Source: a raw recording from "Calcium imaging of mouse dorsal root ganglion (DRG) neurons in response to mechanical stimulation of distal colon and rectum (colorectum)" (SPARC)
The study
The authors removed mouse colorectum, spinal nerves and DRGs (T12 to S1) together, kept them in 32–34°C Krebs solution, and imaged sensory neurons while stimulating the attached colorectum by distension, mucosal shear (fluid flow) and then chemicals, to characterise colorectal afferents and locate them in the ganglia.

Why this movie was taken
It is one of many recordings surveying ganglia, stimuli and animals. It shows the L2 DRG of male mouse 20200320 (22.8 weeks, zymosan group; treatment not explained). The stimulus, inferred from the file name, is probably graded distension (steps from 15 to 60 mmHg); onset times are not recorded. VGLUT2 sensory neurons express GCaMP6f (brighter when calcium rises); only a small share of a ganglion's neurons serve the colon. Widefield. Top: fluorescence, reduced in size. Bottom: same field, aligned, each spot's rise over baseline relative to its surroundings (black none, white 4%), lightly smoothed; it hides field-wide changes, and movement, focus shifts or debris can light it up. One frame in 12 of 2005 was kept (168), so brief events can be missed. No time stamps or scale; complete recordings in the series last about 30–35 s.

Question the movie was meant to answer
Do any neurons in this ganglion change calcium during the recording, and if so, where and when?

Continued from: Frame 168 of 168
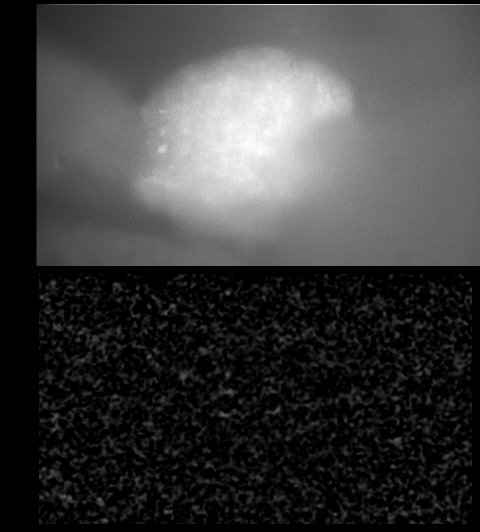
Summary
This L2 ganglion packs sensory somata whose axons reach the periphery and spinal cord. Spikes that invade a soma admit calcium, which GCaMP6f reports. Times assume a recording of 33–35 s. The neuron at the ganglion's edge began above baseline and fell over about 2 s (frames 1–11), consistent with calcium clearance; two other bright spots nearby barely faded, so bleaching is unlikely. A second neuron rose in under a second and returned to noise at about 5–8 s (frames 25–39), then rose twice more at about half that size (frames 56–59 and 64–69).

The ganglion was pulled three times, with onsets about 6.3 s apart and holds of nearly 5 s (frames 70–91, 101–124 and 133–156), by about half, one and two soma widths. A barely visible shift fits an earlier pull at about frames 38–60. Two other distension recordings of this ganglion show four displacements with the same timing, and a matching preparation used 5-s steps of 15, 30, 45 and 60 mmHg (PMC6513768). These are therefore probably the four distension steps. After each of the three clear pulls the tissue returned towards its earlier position.

During the last and largest pull a third, central neuron rose slowly (frames 132–149), and a fourth near the edge fired in two bouts (frames 138–144 and from 147). Both outlasted the recoil and faded by the end. Most neurons showed no convincing local change.

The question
Yes: a few neurons probably changed calcium. The second, just inside the edge, rose by about 2% at about 5–8 s (frames 25–39), with weaker repeats. The third, central one changed at about 26–33 s (frames 132–168), peaking near 4–4.5%. The fourth, near the edge, changed at about 28–33 s (frames 138–168) at 2–4%; the faint camera row crossing it is several times weaker. Neither the third nor the fourth was lit earlier when the tissue lay at the position it held just after release, so movement does not explain their late signal. The first was already declining at the start (frames 1–11). The second, third and fourth also brighten in other recordings of this ganglion, often outside the displacements, so no response can be tied firmly to distension. Displacement could hide weak responses, and ganglion-wide changes cannot be judged.

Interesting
1. The third and fourth neurons responded clearly only during the largest pull. They could be high-threshold colonic afferents, somata excited by tugging on the nerve or ganglion, or neurons active in bouts of their own. In other recordings of this field the third fires before any displacement, and the fourth fires before and after them, which favours ongoing activity. That calcium changed is fairly secure; the cause has low confidence. Record pressure, repeat the top step many times, then pull the nerve with the colon undistended; a calcium-insensitive reference fluorophore would expose movement.

2. The second neuron fired before the first clear pull and repeated at irregular gaps. It is probably spontaneously active, perhaps sensitised in this zymosan-group animal. The events are fairly secure; their cause is unknown. Compare unstimulated recordings between treatment groups, block spikes with tetrodotoxin plus a blocker of resistant sodium channels, and stimulate the colonic nerve.

3. The first, second and fourth somata lie along the same edge, the third more centrally. Active or colonic somata may cluster there, or edge cells may simply be sharper and brighter. Low confidence, with so few cells. Label colonic afferents retrogradely and map responders through the ganglion's depth with confocal or two-photon imaging.

